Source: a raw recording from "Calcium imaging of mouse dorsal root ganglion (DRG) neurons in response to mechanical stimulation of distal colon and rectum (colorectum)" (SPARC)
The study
Colorectum, spinal nerves and T12 to S1 DRGs are removed together and kept in 32–34°C Krebs solution. Ganglia are imaged while the colorectum is distended, sheared by fluid flow or perfused with chemicals, to characterise colorectal sensory neurons and map where they lie.

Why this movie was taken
One recording of many, not chosen for what it shows. L5 DRG, mouse 20200930, saline group; 'Lyr2' is probably a focal layer. VGLUT2 neurons express GCaMP6f (brighter when calcium rises); only a small share serve the colon. Stimulus, from the file name: graded distension, steps from 15 to 60 mmHg; onset times not recorded. Left: widefield fluorescence, reduced in size. Right: same field, aligned, each spot's rise over baseline relative to its surroundings (black none, white 7%), lightly smoothed in space and time. It hides field-wide changes; focus shifts, movement or debris can light it up, and rings or crescents when tissue shifts are probably dust. 175 frames, one kept in 7 of 1225, so brief events can be missed. No time stamps (complete recordings of this series last about 30–35 s); scale not recorded.

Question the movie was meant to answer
Do any neurons in this ganglion change calcium during colorectal distension, and if so where and when?

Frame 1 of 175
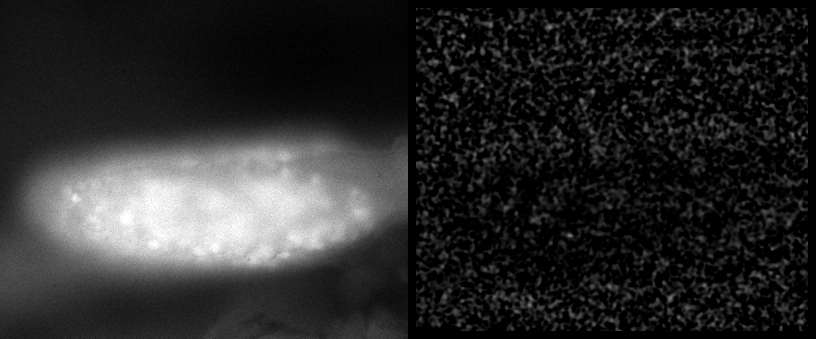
This is an L5 dorsal root ganglion, a capsule packed with sensory cell bodies, each wrapped by satellite glia. Each neuron sends one axon that splits, one branch running to peripheral tissue and the other toward the spinal cord. In colonic afferents, wall stretch opens mechanosensitive channels in the endings. The resulting spikes travel up the nerve, and those that invade the soma open voltage-gated calcium channels, so GCaMP6f brightens. The soma signal therefore reports firing that began in the gut, although calcium can also rise for other reasons. In mice, colorectal afferents are known to concentrate in thoracolumbar and L6–S1 ganglia, while L5 mainly serves the hindlimb, so responders here should be few. Graded distension to 60 mmHg asks whether any exist and, ideally, whether they have low or high thresholds.

For now the ganglion looks quiet. Individual somata stand out mainly at the two ends and along one long margin, while the core is a diffuse glow from overlapping, out-of-focus cells. Brightness here reflects expression, depth and resting calcium together, so bright cells are not necessarily active. The relative-rise map shows mostly noise; one faint speck within the ganglion is too small and too brief, so far, to call a response.

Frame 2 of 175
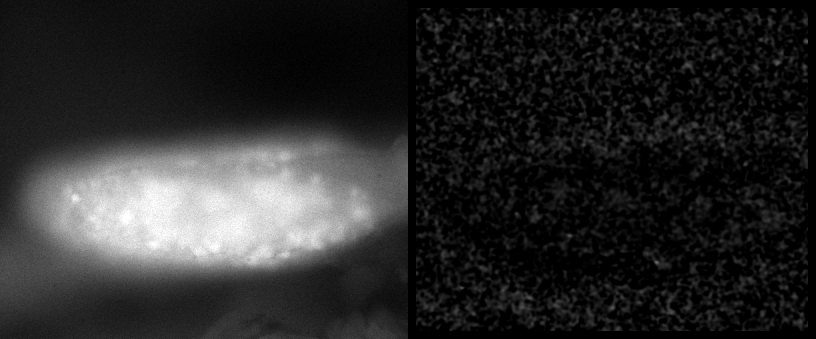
The ganglion's neurons are still at rest: no soma shows a calcium rise that stands clear of the noise. The same cells along the margins and ends keep much the same brightness, and the relative-rise map holds only scattered flicker, weaker than before, much of it outside the ganglion where there are no neurons to fire.

Two faint specks lie within the ganglion. The earlier one persists but has not grown, while a short new streak has appeared on the long margin with the clearest somata. A colonic afferent firing in a train should light most of its round cell body and keep building as GCaMP6f sums the calcium from successive spikes. The streak is narrower than a soma and sits beside small dark flecks at that edge, so a slight tissue or focus shift is more likely than firing. Whether distension has begun cannot be told, so this quiet says nothing yet about thresholds.

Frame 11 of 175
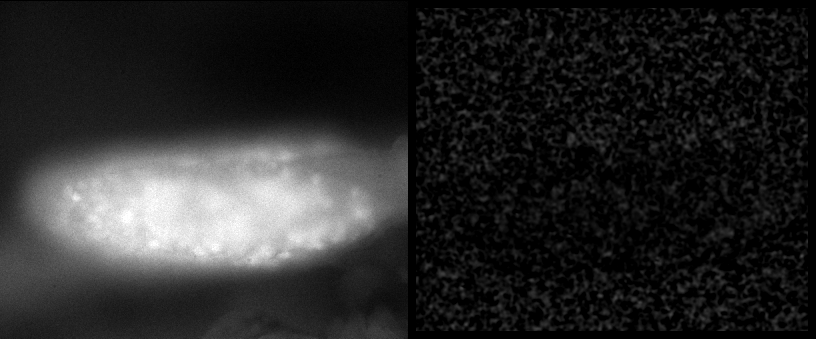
The ganglion is probably being tugged by the first distension step, yet its neurons stay quiet. About a second into the recording the tissue shifts abruptly, by far less than a soma's width, and then holds its new position unsteadily. The same shift comes at the same frame in a second recording of this ganglion and in a distension recording from another mouse, so the stimulus is a likelier cause than drift. The pressure itself is not recorded.

The two specks inside the ganglion stayed small, then faded, as did a similar speck outside it, where there are no somata. That timing fits dust against moving tissue rather than neurons switching off, and none of the specks ever filled a cell body.

If this recording has the usual length, the interval covers roughly two seconds, about half of it after the shift. GCaMP6f should report a sustained spike train in a well-focused soma within that time, so the visible cells are not discharging strongly at this probable first step. Single spikes or activity in the blurred core are not excluded.

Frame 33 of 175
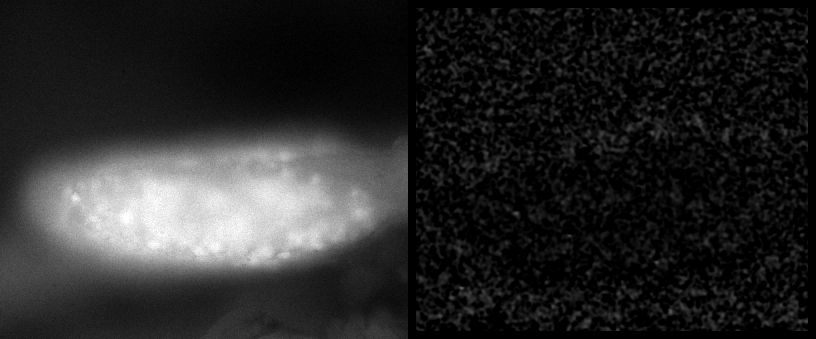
The neurons stay quiet through the rest of the probable first distension step, and no cell body brightens as a unit over what is probably another four seconds. This is plausible for L5: most of its neurons normally serve the hindlimb, which was presumably left behind at dissection, so they have no endings left to excite. In an earlier study with this kind of preparation, only 7 of 791 colorectal afferents lay in L5, and all seven had high thresholds (PMC6513768). Cut axons could in principle discharge spontaneously, but no visible soma shows a sustained calcium rise from that either.

Near the end the ganglion returns abruptly, after holding its shifted position for about 24 frames, or four to five seconds. That matches the five-second pressure steps of the earlier study, so this probably marks release of the first step. The faint band that then appears along the blurred long margin follows the tissue edge rather than filling round cells, and pinpoint specks lie outside the ganglion as well as inside. Both fit the returning tissue, not firing.

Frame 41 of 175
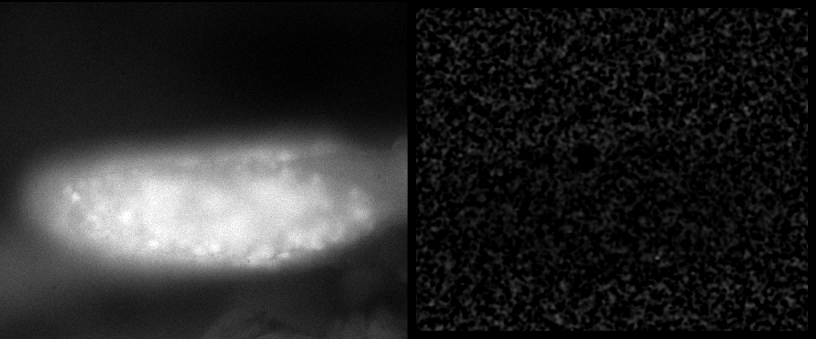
The ganglion is probably entering a second distension step, and no neuron has started a calcium rise in response. Over about a second and a half, the tissue first stays in its unshifted position and then, near the end, jumps again as it did about a second into the recording. The faint band along the blurred margin fades with that jump, and the pinpoint specks inside and outside the ganglion change with it, as expected for moving tissue rather than recovering neurons.

A round patch somewhat wider than the clearest somata stands out dark in the relative-rise map, just inside the blurred margin. No calcium is being lost there: the unprocessed fluorescence at this spot has stayed level since the first frame, and the patch was already darker than its surroundings then. The map shows only rises over a baseline that is probably drawn from the whole recording, so a steady dark patch most simply marks a cell at rest below that baseline. Its round, cell-like outline makes a neuron likelier than a drifting speck.

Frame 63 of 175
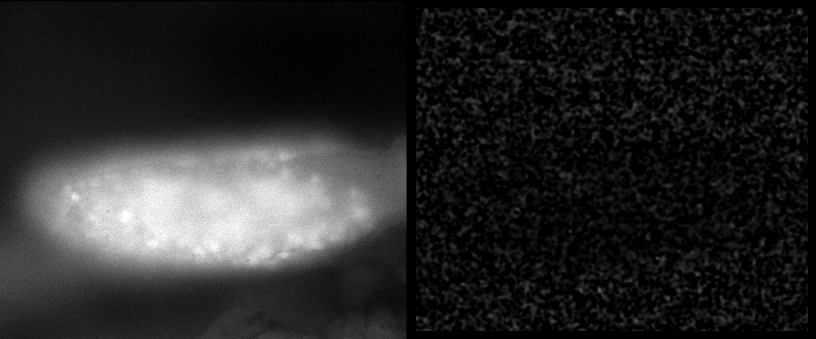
The neurons remain quiet through most of a probable second distension step. The ganglion keeps its shifted position for this interval, probably about four seconds, and no cell body brightens as a unit and then holds or builds that rise, as expected if spikes were arriving in a train. The pinpoint on the margin with the clearest somata only flickers and never spreads across a cell.

The dark patch near the blurred margin seems to weaken, return and then fade out, but the fluorescence of the tissue there stays level for nearly all of this time. The flicker is therefore noise around a cell at steady resting calcium, not a neuron repeatedly losing and regaining it. Only at the very end may it creep up by a few tenths of a percent, which is too little to call a response.

A tiny faint ring appears at the end, near the small somata at one pole. Nuclear exclusion of GCaMP6f could leave a hollow soma, but dust on shifting tissue is likelier unless the ring persists and brightens. If the shifts do mark distension, the visible cells are either not colonic afferents or still below threshold after two steps.

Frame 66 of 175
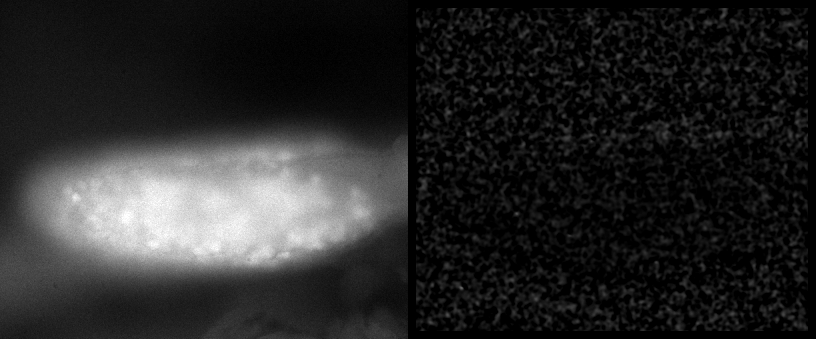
The probable second distension step is being released, and no neuron begins a calcium rise in this interval, which is probably only about half a second. The ganglion returns abruptly to its unshifted position after about 24 frames, the same duration as the first shift. The faint band along the blurred long margin returns with it over the last two frames, as it did at the first release. It again traces the edge without resolving into round cells, so the recurring tug on the tissue explains it better than synchronous firing of a row of neurons. That regular timing now ties the movement to the stimulus, though the link remains an inference.

The tiny ring near the small somata at one pole loses its outline instead of brightening, leaving at most a pinpoint. A soma receiving a continuing spike train should have held or built its signal, and even after a burst GCaMP6f usually takes several hundred milliseconds to fade. The ring was also barely above noise, so dust or chance flicker remains likelier than a hollow soma.

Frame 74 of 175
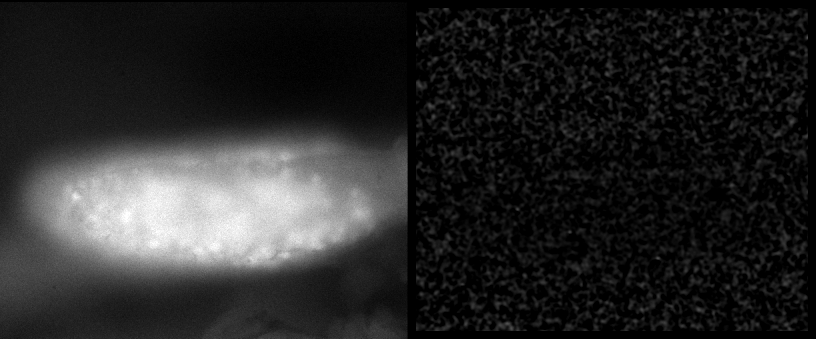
The neurons remain almost quiet between probable distension steps, for about another second and a half. The ganglion holds its unshifted position until the end, when it jumps again after a gap of about eight or nine frames, much like the gap before the second shift. This probably starts a third pressure step. The faint band along the blurred margin is lost with that jump, so it again follows tissue position rather than calcium in a row of cells.

The cell that lay under the dark patch may have begun to change. Its fluorescence sits about 0.7% above the level held since the start, enough to fill in the patch in the map. The earlier unshifted gap brought no such rise, so position alone does not explain it, but it is too small to call firing.

Two tiny marks persist at fixed places, one just inside the margin with the clearest somata and one on it, and both change form. Calcium entering through a spiking soma's membrane should spread through its cytoplasm and brighten most of the cell, but neither mark does. Dust against moving tissue is the likelier source.

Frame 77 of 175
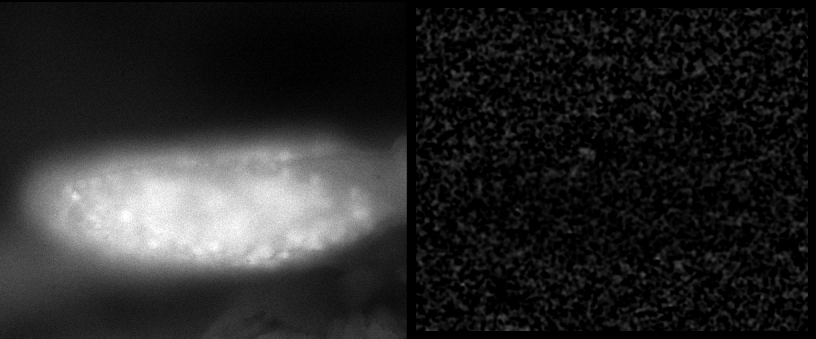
The ganglion has its first good candidate for a responding neuron, and it rises about half a second after a probable third distension step begins. The ganglion shifts at the start of this interval. Two or three frames later, a compact patch about as wide as a soma climbs above the noise just inside the blurred long margin, at the place that had looked dark. The cell's fluorescence jumps by nearly 2% between one kept frame and the next, or within about two-tenths of a second, as GCaMP6f can after a spike burst. An out-of-focus soma would look diffuse and weak like this.

Two earlier shifts of the ganglion produced no such signal here, which argues against movement as the whole cause. If this is a colonic afferent, silence during the first two steps would suit a high threshold, although the pressures are not recorded. The case still rests on very few frames: the patch is ragged, and a speck outside the ganglion also brightens and fades. A firing neuron should hold or build in place, whereas movement or noise should break the patch up. The other somata remain quiet.

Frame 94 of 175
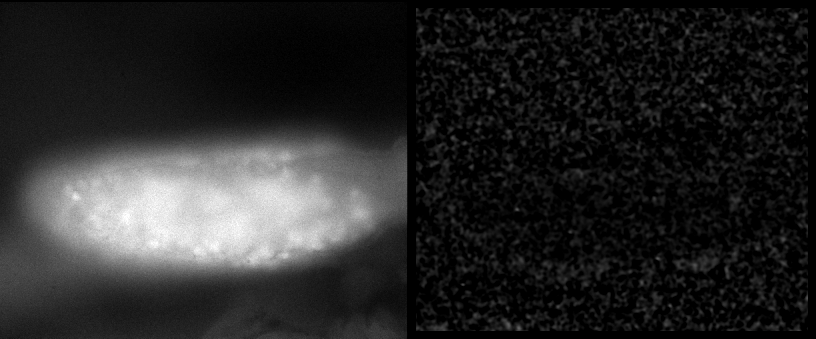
One neuron has probably fired a burst at the start of a held distension step and is now adapting. The candidate just inside the blurred margin passes the test set earlier: its signal stays in place and builds to about 4% above rest within roughly a second. It then falls with a time constant of probably about three seconds. It becomes hard to see in the map within two to three seconds of appearing, but the cell has not recovered, because at the end it is still more than 1% above its early resting level. A quick rise and slower fall at a fixed spot fit calcium entering with spikes and then being cleared. The rise is probably diluted by out-of-focus glow.

The ganglion keeps its shifted position throughout, so tissue movement cannot easily explain a signal that rises and then falls. The bands that strengthen along the margin with the clearest somata do follow the edge, without filling individual cells. If this is a colonic afferent, its discharge wanes under probably constant pressure, which suits an adapting response, but spontaneous firing that happened to start then would look the same.

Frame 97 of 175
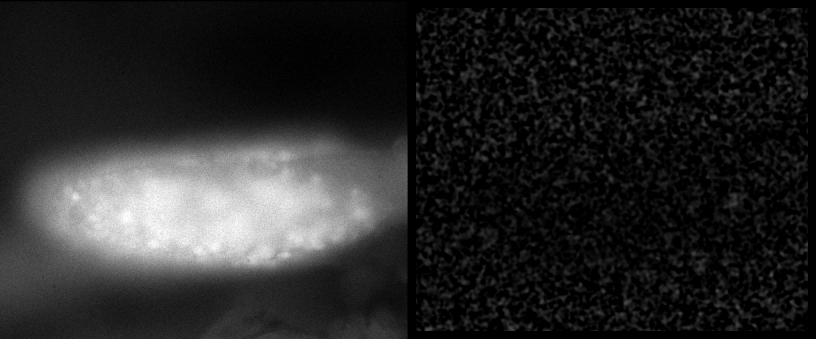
A second neuron is probably active near the pole where the tissue narrows, late in a probable third distension step. A faint, roughly soma-wide patch is already present there at the start and stays in place for probably about half a second, at a little over 1% above its usual level. GCaMP6f can hold such a plateau if a neuron keeps firing slowly, or while calcium is still being cleared after a burst. In another recording of this ganglion, focused at a different layer, a stronger compact signal rises at the same spot during the corresponding shift. A real neuron therefore very probably lies there. The evidence in this movie alone is weaker, because the patch becomes slightly more compact but does not clearly build.

Meanwhile, the diffuse bands along the margin with the clearest somata fade and break up as the ganglion starts back toward its unshifted position. The polar patch was present before this return and does not fade with the bands, which argues against movement as its source. The cell inside the blurred margin is near the noise in the map but has not returned to its early resting level.

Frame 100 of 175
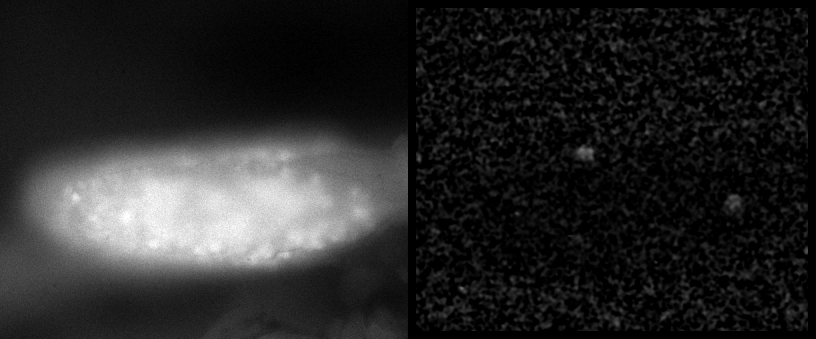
Two neurons are now probably active over the same half-second or so, just as the ganglion returns to its unshifted position. The neuron inside the blurred margin fires again before it had recovered: its signal lies in the same place as before and jumps from about 2% to 4% above rest in a single kept step of about two-tenths of a second. That abruptness fits a spike burst loading the soma. The polar candidate meets the test set earlier, staying in place and building into a compact, soma-wide signal.

The return comes about 24 frames after the shift, as in the earlier cycles, so it probably marks release of the third step. The marginal cell's second rise therefore follows release rather than the onset of pressure. It could be a response to the gut wall recoiling or contracting, or unrelated firing. The earlier returns brought no comparable rise in this cell, so a simple effect of position is unlikely. The polar signal began before the return and so is not clearly tied to it. Most other neurons stay quiet, as expected if few L5 cells serve the colon.

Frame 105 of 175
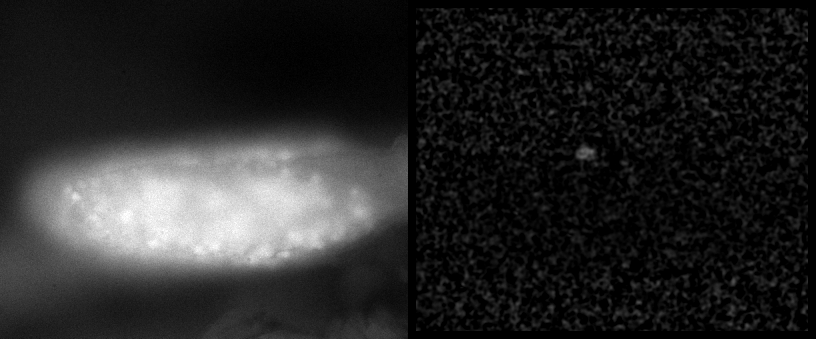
The polar neuron has probably stopped firing and is clearing its calcium, while the neuron inside the blurred margin stays active or is still recovering. The polar signal peaks near 2% early in the interval, then shrinks and fades in place until it is almost lost, all within about a second. The fall starts before the ganglion shifts again at the very end, although that shift may hasten the last part. It suits GCaMP6f after spikes cease. The marginal cell holds about 4 to 5% above rest with little change, so its soma probably received more spikes or a larger calcium load.

The separate time courses argue against one shared tissue movement, because both cells sit in the same unshifted ganglion for most of this time. They also argue against one shared trigger: the polar signal was present before the marginal one jumped, and it ended first. Different thresholds and adaptation could still explain that, as could independent spontaneous firing. No other neuron joins in.

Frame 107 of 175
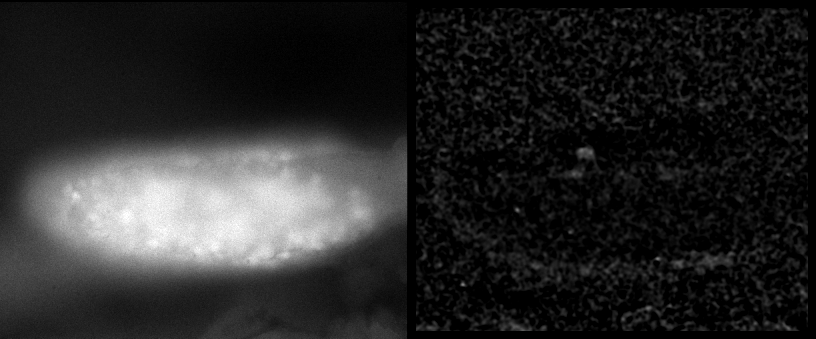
The neuron inside the blurred margin still holds raised calcium, probably from continued low-rate firing or slow clearance, as a probable fourth distension step begins. The ganglion jumps abruptly, further than at the third shift and on the same regular schedule. The cell's signal stays in place at more than 4% above rest, over what is probably about four-tenths of a second. It was bright before the shift began, so this movement cannot have created it, and the new step adds no clear extra rise.

The shift shows in several structures at once: a broad band returns along the margin with the clearest somata, a pinpoint there gains a dark partner as a displaced sharp object would, and a ring appears in material outside the ganglion. A smaller, fainter patch also emerges just deeper than the active soma, with a thin strand beside it. Its onset coincides with the jump, as moving cell edges would, so it is not good evidence for a neighbouring neuron joining in. The distending gut probably tugs the ganglion through its nerve, although no pressure record confirms it.

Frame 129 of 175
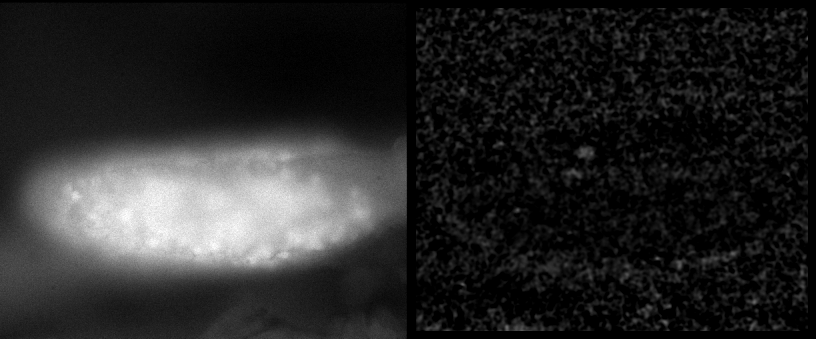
The neuron inside the blurred margin keeps its calcium raised through nearly the whole of a probable fourth distension step, about another four seconds. Its signal stays in place and drifts down only slightly, from about 4.5% to just under 4% above rest; the apparent dip midway is close to the noise. The earlier burst fell several times faster, so clearance alone would probably have lowered it more. Continued low-rate firing fits better, although a larger calcium load can clear slowly from a DRG soma. A sustained discharge would suit held pressure, but the rise began before this step, so the step did not start it.

The deeper patch persists with the edge band for as long as the ganglion stays displaced, so it behaves like moving tissue and does not support a second neuron. A small spot toward the narrowing pole brightens by about 1% for roughly half a second partway through, too weak and brief to call a response. The polar neuron itself stays quiet, which is unexpected for an afferent that answered the previous step and weakens its link to distension.

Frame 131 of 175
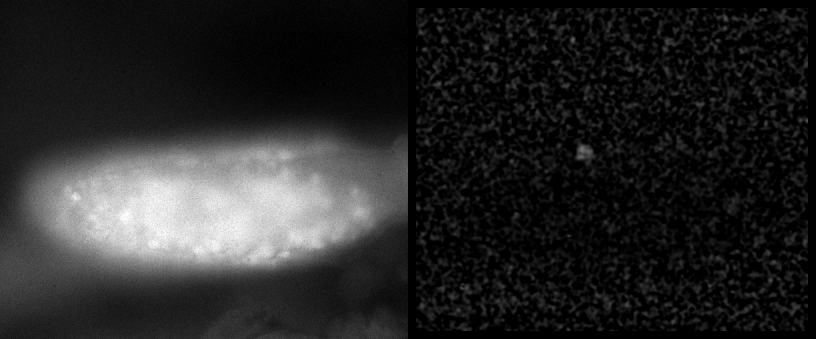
The neuron inside the blurred margin still holds raised calcium while the ganglion jumps back, which is the best separation so far of firing from movement. Over what is probably about four-tenths of a second, the edge band along the opposite margin thins to a short remnant and is then lost, yet the soma-wide signal stays in place at just under 4% above rest. It looks slightly brighter and more compact in the map, but the cell's own fluorescence is essentially unchanged, so this gain probably comes from the tissue settling rather than from new spikes. Displacement was therefore not sustaining the signal.

The ganglion had been displaced for about 24 frames, as in each earlier cycle, so the probable fourth distension step has just ended. The cell's calcium does not drop at once. Slow clearance or continued firing could both explain that.

The deeper patch disappears along with the band, confirming that it belonged to the movement. A very faint patch near the narrowing pole appears at the end. It could be the polar neuron firing again, but it is barely above noise and would need to build in place.

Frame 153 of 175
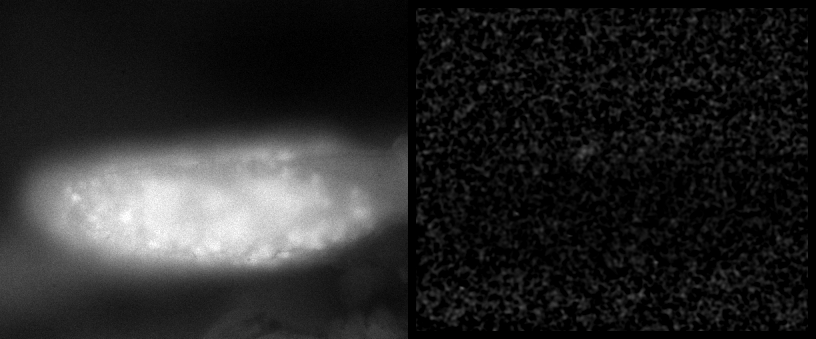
The neuron inside the blurred margin is probably winding down after the last distension step: its spikes are becoming sparse or have stopped, and calcium is being removed faster than it enters. In sensory neurons the plasma-membrane calcium pump is the main route out, helped by uptake into internal stores (PMC3481352). Over probably about four seconds the cell falls from just under 4% to below 3% above its early rest, in place, while its patch becomes broader and fainter with only small, noise-like recoveries. The ganglion makes no further jump, so movement is not an obvious cause. The raised signal has now lasted around ten seconds. Its decline follows the end of the probable fourth step, which would suit an afferent losing its drive, but it is gradual and not locked to release, so waning spontaneous firing fits too.

The polar neuron may have fired briefly again. Its faint patch becomes slightly clearer in the same area early on, then is lost within about a second and a half. It follows the tissue's return, so a change in position may contribute, and it remains close to noise. No other neuron is recruited.

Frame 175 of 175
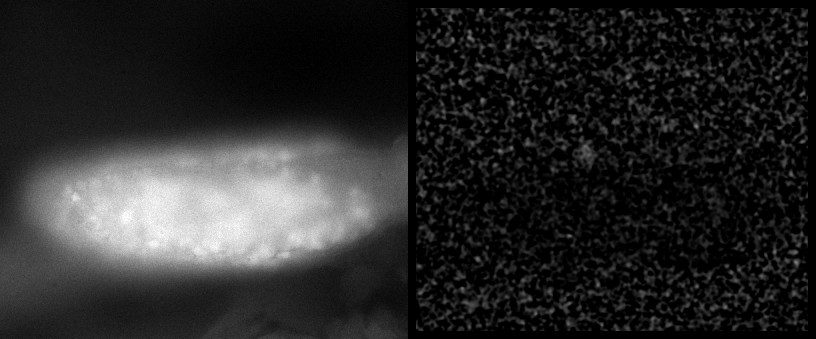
The neuron just inside the blurred margin clears most of its calcium and then probably fires again, with no new distension step to explain it. Its signal becomes hard to see within about a second and a half, though the cell stays a little over 1% above its early resting level. After roughly another one to two seconds it climbs again in the same place, to about 3% over about a second. The ganglion makes no jump, so renewed spiking is likelier than movement. The last frame is noisier everywhere, probably because smoothing has fewer frames there, so it cannot show a further rise.

The three rises lie at the same spot and are soma-wide, so they very probably belong to one neuron. The first began just after a probable third step, the second at its release, and this one some seven seconds after the last step ended. The first suits a high-threshold colonic afferent, but this late rise suggests that the cell also fires without a pressure step. A spontaneous contraction of the gut, after-discharge or ongoing firing could be responsible. The other visible somata stay quiet, as expected for L5.

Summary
Sensory neurons of this ganglion send axons to the periphery. Spikes arriving from nerve endings can open calcium channels in the soma, and GCaMP6f reports the calcium. Times assume a 30–35 s recording. The ganglion shifts four times, at about frames 7–31, 40–64, 74–97 and 105–130, each for four to five seconds. Two other distension recordings share this schedule and a shear recording does not, so the shifts probably mark the pressure steps. Most visible somata stayed quiet. One neuron just inside the blurred margin rested through the first two steps. It began to rise at 13–15 s (frame 77), just after the third step began, reached about 4%, and partly decayed while the step was held. It jumped again at 17–20 s (frame 99), as that step ended, stayed raised for about ten seconds, fell, and rose once more near the end with no step. A polar neuron was active around frames 93–105.

The dark spot of frame 41 was this same neuron at steady rest, not a fall in calcium. The patch lying deeper (frames 94 and 107–129) follows tissue movement.

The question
Yes, one neuron changed calcium with good confidence: its three rises are soma-wide, lie in one place, and do not follow the tissue shifts. The polar neuron is a weaker candidate here, but another recording of this ganglion shows a stronger signal at the same spot during the third step. Whether distension caused these rises is only partly answered. Onset about half a second into the probable third step, after two silent ones, suits a high threshold; in earlier work all seven L5 colorectal afferents were of that kind (PMC6513768). Against this, the second rise came at release and the third came without a step. The polar cell was silent at the fourth step, and the marginal cell did not respond visibly in the other recording, possibly because it lay out of focus. Silence elsewhere does not exclude weak responses, single spikes or activity in the blurred core.

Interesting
1. The movement of the ganglion may itself record the stimulus, since the gut probably tugs the attached nerve. Moderate to high confidence in the schedule, none in the pressures. Test: record pressure alongside the images and compare onsets.

2. The marginal neuron's first rise decayed with a time constant of about three seconds under held displacement, but the second lasted about ten seconds and outlived the fourth step. The cell may have switched from an adapting burst to sustained or after-discharge firing, or slow clearance and store release may have prolonged it. Moderate confidence in the time courses, low in the cause. Test: record spikes from the nerve during repeated identical steps, then block store release.

3. The polar neuron was active during the third step in two recordings but not in the fourth. It may desensitise, respond to something other than pressure, or fire independently. Low confidence. Test: vary the order of pressures, image without distension, and trace retrogradely from the colon to see whether either cell serves it.

